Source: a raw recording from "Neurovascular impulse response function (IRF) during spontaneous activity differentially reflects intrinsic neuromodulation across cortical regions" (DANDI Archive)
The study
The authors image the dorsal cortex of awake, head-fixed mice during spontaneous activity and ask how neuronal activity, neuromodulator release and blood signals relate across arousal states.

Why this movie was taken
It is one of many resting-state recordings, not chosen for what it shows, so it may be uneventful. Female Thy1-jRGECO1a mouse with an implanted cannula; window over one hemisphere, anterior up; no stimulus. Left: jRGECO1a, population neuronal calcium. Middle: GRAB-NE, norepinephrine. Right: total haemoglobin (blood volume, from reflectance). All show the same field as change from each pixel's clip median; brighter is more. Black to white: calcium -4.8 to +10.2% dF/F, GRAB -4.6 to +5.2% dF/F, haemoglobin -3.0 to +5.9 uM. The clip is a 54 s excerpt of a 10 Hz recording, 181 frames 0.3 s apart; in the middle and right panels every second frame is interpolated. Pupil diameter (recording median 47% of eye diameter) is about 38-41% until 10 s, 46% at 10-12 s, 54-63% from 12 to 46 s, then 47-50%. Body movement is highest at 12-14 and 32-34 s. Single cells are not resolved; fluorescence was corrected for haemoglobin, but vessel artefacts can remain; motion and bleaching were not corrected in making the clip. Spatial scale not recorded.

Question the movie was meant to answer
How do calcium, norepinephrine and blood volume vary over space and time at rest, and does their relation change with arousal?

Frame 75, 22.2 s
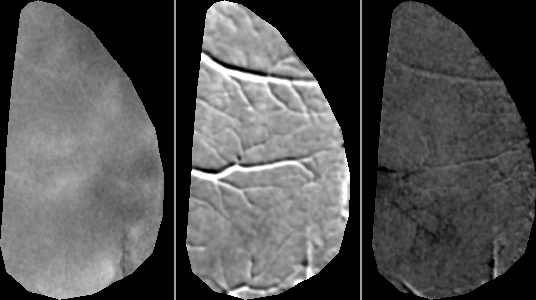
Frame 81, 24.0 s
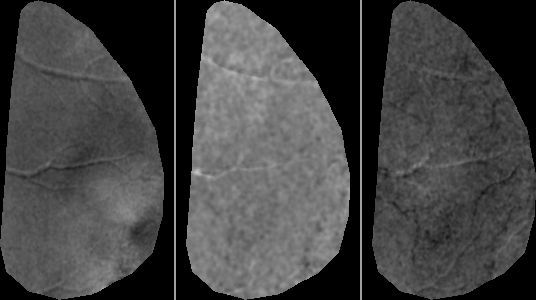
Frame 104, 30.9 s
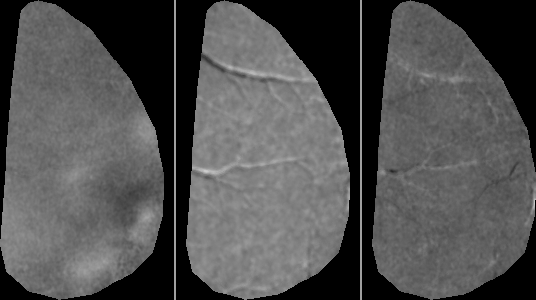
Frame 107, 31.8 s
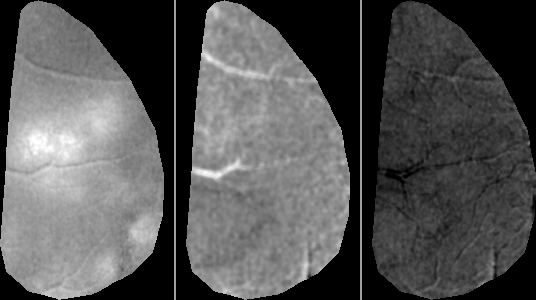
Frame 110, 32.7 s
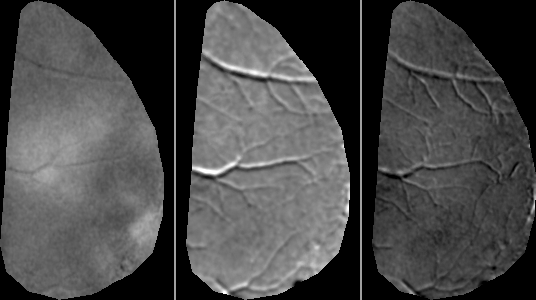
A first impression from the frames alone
Lateral alternation may be an undersampled rotating wave rather than two areas switching. Seen: activity is in the anterior lateral strip at 23.1 s and in the posterolateral patch with a dark edge spot by 24.0 s; at 24.6 s strip and patch are both active. My notes add a step back along the edge at 23.4 s, then patch at 27.6 s and edge from 28.5 s. At 29.1 s anterolateral cortex is active and mid-lateral cortex is low. At 44.4-44.7 s a curved ridge runs from the anterolateral edge to the patch between two lows. Active zones and lows that change places around one region could be phases of a wave circulating around lateral sensory cortex. Known: rotating waves have been reported in mouse cortex. Inference: 0.3 s sampling would turn rotation into apparent flip-flops. This would explain both the reversals and the moments of joint activity that strict mutual inhibition does not. Successive whisker or other sensory inputs remain an alternative.

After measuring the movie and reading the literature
Side-cortex switching shows no clear rotating wave
In one resting mouse, patches at the side of the cortex do take turns and activity tends to spread inward from the edge, but at the movie's sampling there is no clear closed rotation, and faster rotation cannot be tested.

The missing test comes first: the original 10 Hz calcium was not available, so rotation faster than the 0.3 s sampling cannot be settled here.

Lateral cortex does change places as described. The lateral edge is active at 23.4 s, the patch from 23.7 to 25.5 s with joint edge activity at 24.6 s, the patch again at 27.6 s, and the posterolateral edge around 28.2 s. The curved ridge at 44.4-44.7 s is present.

A wave circling one point is not well supported. Patch and posterolateral edge keep their sign for a median of three frames in two of two movies of this mouse, longer than in shuffled frames. This rules out flips at every sample, as a half-turn per frame would give. It does not rule out a wave making about one whole turn per frame, near 3.3 Hz, which would look still.

At slower rates the tests could see rotation. Injected rotation at 0.4-1.2 Hz was detected in 99-100% of trials near the patch, where the movie itself showed none (p 0.17-0.64). The longest lateral rotations matched chance in three of three bands in this movie, and in two of three in the second (p 0.03 in the other, uncorrected). Across five movies, persistent singularities were not in excess, although the longest track was high in some bands of three other movies.

Evidence the other way is real but partial. One ring in upper lateral cortex has clockwise order (p 0.008; 0.03 after scanning centres). It is weaker in the second movie (p 0.08) and covers only the lateral and lower half of the ring. Nearer the patch, the far side reverses. One-way spread explains this better.

That spread is seen directly: in the posterolateral quadrant lateral sites lead medial ones in two of two movies of this mouse, with raw or mean-removed signals, and not in the other single-window mouse. The bilateral mice show no significant left-right order. It is a one-animal result, and its cause is untested.

Processing matters. Calcium keeps every third 10 Hz frame, so fast activity is aliased. Subtracting the hemisphere mean helps create the apparent exclusivity of patch and edge: without it they are high together about as often as chance. The order of patch and posterolateral edge also changes with processing. The inward order does not.

The record does not mention this, and its paper was not found. Local waves in waking mouse cortex are known from voltage imaging (PMC10015011).

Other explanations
- Rotating wave behind these flip-flops (about 8%). For it: one ring at y168,x112 has clockwise asymmetry in the main movie (p 0.008; 0.03 scanning centres at lag 0.3 s, 0.11 at 0.6 s; raw p 0.007), and frames 77-98 give 0.91 net turns (null SD 0.89; direction index p 0.02, post hoc centre). In the second movie the sign is the same but p is 0.08-0.14, and ring winding at 0.5-1.5 Hz lasts 12 frames against a null mean of 7.7 (p 0.03 of 6 tests). Against: the asymmetry fills only the lateral and lower half of the ring. In 3 of 3 rings nearer the patch the far side reverses, as one-way flow would give (net p 0.17-0.64 main; second movie 0.24, 0.05, 0.15, anticlockwise). Frames 143-152 gave no significant rotation on any of 3 rings (p 0.07-0.29).
- Stroboscopic aliasing, not excluded. Half-turn sampling (about 1.67 or 5 Hz) would flip every frame, unlike the data. Whole-turn sampling (about 3.3 or 6.7 Hz) would look stationary, so slow dwell does not exclude it. Fixed-rate bursts there were detected in only 4-8% of trials; with 0.5 Hz jitter 67-71%. Most other tested rates gave 68-100%.
- Strict mutual switching. Patch and PLE exceed 1 SD together in 0 of 181 frames (chance 5) and 1 of 181 (chance 6) after subtraction, but 7 and 8 without it, with r +0.32 and +0.24. Subtraction helps create the exclusivity.
- Vessel, motion or mask-edge artefact: unlikely for broad zones, possible for the dark spot.

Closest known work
Nearest opened: PMC10015011 (passages), voltage imaging of waking mice with more local sources, sinks and saddles and fewer plane waves than under anaesthesia. Same: local, varied spread in waking cortex. Differs: voltage signal; lateral alternation not seen in the passages read. It cites Huang 2010 for spirals.
- PMC8055070 (opened, passages): anaesthetised mice, 0.5-4 Hz voltage waves, sources favoured in primary somatosensory cortex.
- PMC5648115 (opened, passages): Thy1-GCaMP6 widefield; front-to-back delay under anaesthesia (about 160 ms), deteriorating on waking. Different axis and shorter lag.
- PMC8385384 (opened, passages): flow analysis of widefield calcium; sensorimotor structures; rotation terms gave no relevant match.
- PMC13544912 (opened, passages): wave model; its references list Ye et al. 2023 on brain-wide spiral waves, not found or read.
- PMC4433058 (Huang 2010): attempted, not open.
Left as new: only a lateral-to-medial 0.3 s order in two recordings of one mouse.

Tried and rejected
- Phase singularities, 5 movies, 3 bands: tracks of 3 or 5 and more frames not in excess. Contrary values, about 2-2.7 null SD: longest track in other2 and other6 at 0.25-0.8 Hz and other3 at 0.5-1.5 Hz; total count in other2 at 0.25-0.8 Hz. This test had no positive control.
- Lateral ring winding, main: longest runs 14, 13, 8 frames against null means 15.8, 12.8, 8.4; most frames at one centre, 0.25-0.8 Hz, p 0.08. One injected 6 s, 2% rotation exceeded the 95% null for run length in 93-100% of trials; the mean-frames totals were insensitive, and most-frames was insensitive in two of the three bands. Second movie: 17, 13, 12 frames, p 0.41, 0.72, 0.03.
- General time order (antisymmetric lag 0.3 s): above null in 4 of 5 movies (p 0.005-0.015; 0.06 in the fifth), so activity is ordered, but this does not identify rotation.
- Loop order among sites: patch-to-PLE p 0.17 main, 0.035 second movie; on raw signals PLE leads patch in both (p 0.007, 0.025), so order depends on processing.
- Shared posterior flow: absent laterally in main (p 0.75), anterior in the second movie.

